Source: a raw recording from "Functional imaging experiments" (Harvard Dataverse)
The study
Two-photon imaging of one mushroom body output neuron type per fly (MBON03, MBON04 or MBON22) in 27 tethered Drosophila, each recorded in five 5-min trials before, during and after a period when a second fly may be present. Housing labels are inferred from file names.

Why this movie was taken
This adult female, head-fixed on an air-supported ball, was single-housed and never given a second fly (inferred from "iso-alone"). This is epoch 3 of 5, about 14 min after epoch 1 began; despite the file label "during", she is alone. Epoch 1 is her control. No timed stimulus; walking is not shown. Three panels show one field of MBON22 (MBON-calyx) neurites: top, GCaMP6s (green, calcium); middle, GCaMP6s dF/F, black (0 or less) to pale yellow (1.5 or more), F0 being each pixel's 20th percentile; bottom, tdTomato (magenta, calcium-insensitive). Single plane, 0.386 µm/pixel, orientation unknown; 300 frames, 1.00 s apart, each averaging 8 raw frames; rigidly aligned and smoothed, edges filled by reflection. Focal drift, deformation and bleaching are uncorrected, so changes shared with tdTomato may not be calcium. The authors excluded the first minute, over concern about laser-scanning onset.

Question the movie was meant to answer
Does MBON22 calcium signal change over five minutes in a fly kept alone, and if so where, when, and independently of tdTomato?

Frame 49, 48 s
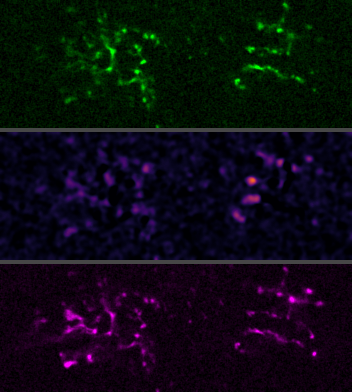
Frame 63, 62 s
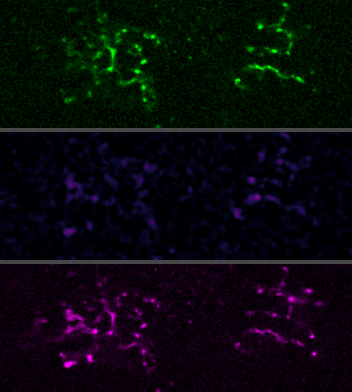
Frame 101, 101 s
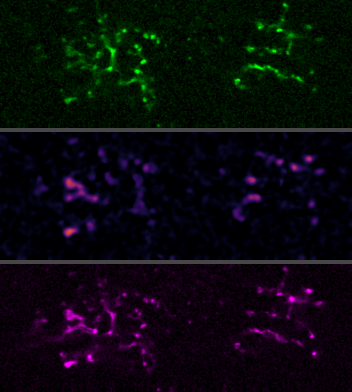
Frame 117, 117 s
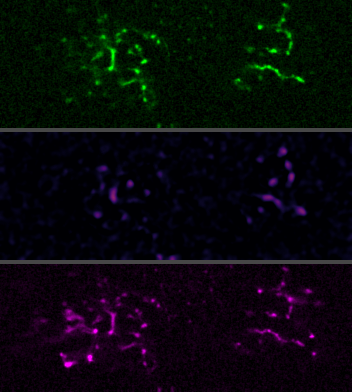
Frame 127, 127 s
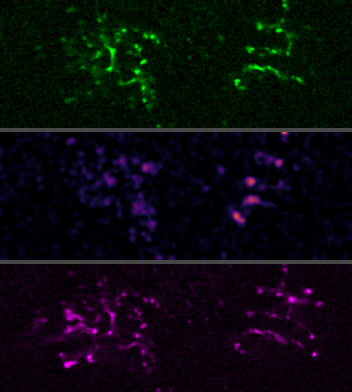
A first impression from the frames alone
Recurring seconds-long GCaMP rises in thick branches of a fly with no partner and no timed stimulus. Seen: the fork and swellings brighten in dF/F again and again (for example 51, 85, 101, 137, 163, 184, 248 and 292 s) and return near baseline between (68, 112, 154, 197, 260-265 and 299 s). tdTomato outlines stay nearly constant. By the notes' measurements, GCaMP/tdTomato rises about 1.4- to 2.4-fold from 53 s on, at irregular gaps of 17-43 s. The unsaturated parts show the same rises. Inference: repeated bouts of sustained drive to MBON22, or to a co-labelled neuron, from internal state or unrecorded walking. Such ongoing fluctuation would set a noise floor for any social effect in this dataset.

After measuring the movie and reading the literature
Untriggered calcium bouts confined to one branch type
In one fly sitting alone with no timed stimulus, one set of thick labelled branches brightened again and again in the calcium channel, at the same moment on both sides of the image (21 of 21 bouts over three recordings), while four neighbouring branches did not; one and two hours later the swings were weak and then nearly absent.

What could not be tested comes first: there is no GFP control, volume, walking record or second fly. The cause, the cell identity and any claim beyond this fly are open.

What is seen: in three of five recordings of a lone fly, one class of labelled branches, rich in tdTomato and poor in GCaMP, goes through bouts of raised GCaMP. With the first minute excluded, the GCaMP/tdTomato ratio of the fork rises at least 1.3-fold in 21 of 21 bouts (9 in this movie, 1.36-2.69-fold). The bouts were picked on the fork, but regions not used for picking agree: 20 or 21 of 21 in two swellings and in two spots of the other group. Four GCaMP-rich branches gave 0 of 21 each. The reader saw one group; the bouts occupy the outer side of both, at zero lag (r=0.93, null maximum 0.31).

Focus explains part. Fork tdTomato rises in all ten peaks (1.04-1.37) and tracks the bouts at 0.65; tdTomato patterns predict 40-48% of the trace. Yet the medial swelling rises up to 3.1-fold with tdTomato at 0.94-1.02. Regressing out ten tdTomato components and each region's own tdTomato leaves about 60-70% of the amplitude and a left-right correlation of 0.77-0.88, though two flat branches also share residuals at 0.67. Jerks in epochs 4 and 5 cancel in the ratio (1.73 v 1.80; 1.25 v 1.29); in epoch 2 they do not (1.55 v 1.23), as if calcium rose with movement. I infer calcium plus displacement, perhaps from shared behaviour.

One hour on, only 1 of 6 fork peaks is a ratio rise, and after two hours swings are nearly gone: detrended log-ratio SD is 0.25, 0.36, 0.33, 0.15 and 0.07 across epochs. The level then sits near the top of this movie's range, but below epoch 1's peaks. That is one fly, and bleaching, a lasting plane change or falling references could do it.

Averaging and smoothing cannot restrict 10-30 s rises to one branch class. The dF/F panel does exaggerate dim branches, and fold size depends on background (2.5-4.0).

The nearest paper I opened reports brain-wide activity with walking bouts (PMC10168698). What remains is the branch specificity in an MBON22-labelled field and the fading of swings in this fly. Whether these branches are MBON22, whose dendrites span calyx, pedunculus and lateral horn (PMC4273437), or a second cell, is untested. The archive's treadmill estimates would test the walking idea. For this fly, the first reader's caution about a noise floor holds; for the dataset it is inference.

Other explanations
(a) Focus or z artefact alone, about 10%. For: the tdTomato covariance above. Against: flat-tdTomato swelling, jerk control in two epochs, 0 of 21 in each reference. Sideways or axial entry of an unseen GCaMP-rich process is not excluded without a volume, but would have to copy the tdTomato outline (0.94) and act on both sides. 
(b) A second labelled cell type rather than MBON22, about 40% as to identity, compatible with the best explanation. For: GCaMP/tdTomato of 0.2-0.3 v about 1.5 in neighbours and independent dynamics. Against: one neuron with distinct resting calcium or tdTomato trafficking would look the same. 
(c) Internal slow rhythm, about 20%. Against: irregular gaps, weak autocorrelation side peak (0.25 at 42 s; none in epoch 2). 
(d) Laser onset, about 3%: bouts persist to 289 s. 
(e) pH or other non-calcium change of GCaMP in these branches only, about 5%: needs the GFP control.

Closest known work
Nearest: PMC10168698 (passages opened), Aimon et al. 2023: spontaneous walking bouts come with a global rise in activity in the adult fly brain; it cites walking-correlated dopaminergic neurons of the mushroom body. Same: untriggered bouts of activity. Differs: walking was measured; MBON22 is not in the passages read. Left as new: bouts in the MBON22-labelled field, limited to one branch class (0 of 21 in neighbours), fading over two hours in one fly. 
PMC4273437 (passages opened): anatomy; MBON-calyx/MB-CP1, one cell in its table, dendrites in calyx, posterior pedunculus and ventral lateral horn. No activity. 
PMC4273436 (passages opened): MBON-calyx driver MB242A in a sleep screen, not replicated with a second effector. No imaging in passages read. 
PMC5800849 (search abstract only): persistent aSP13 activity; other cells. 
PMC13724273 (search abstract only): bistable slow activity in sleep-control neurons, competitive between hemispheres; these bouts are synchronous.

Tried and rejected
Rejected as full causes: in-plane motion (shift SD 0.11-0.19 px, |r|<=0.10 with bouts); repeated frames (none); saturation (unsaturated pixels show it); spread from bright neighbours (flat); strict periodicity. PROCESSING: the dF/F panel was not used for measurement. Averaging 8 raw frames (1 s) and smoothing cannot create 10-30 s rises in one branch class and not in neighbours; edge reflection cannot reach these inner regions at sub-pixel shifts; excerpting is not involved, as all 300 frames were used. The 20th-percentile F0 exaggerates dF/F in GCaMP-poor branches, so dF/F colours overstate relative size; contrast clipping and background choice alter fold values (2.5 to 4.0) but not their presence. Single-plane imaging could contribute, as above. My detrending (30 s sigma) removes slower change. Antiphase in the stem (dF/F at 197, 274 s): GCaMP and tdTomato change together, so not calcium evidence. A lead of displacement over calcium: too broad at 1 s to claim.

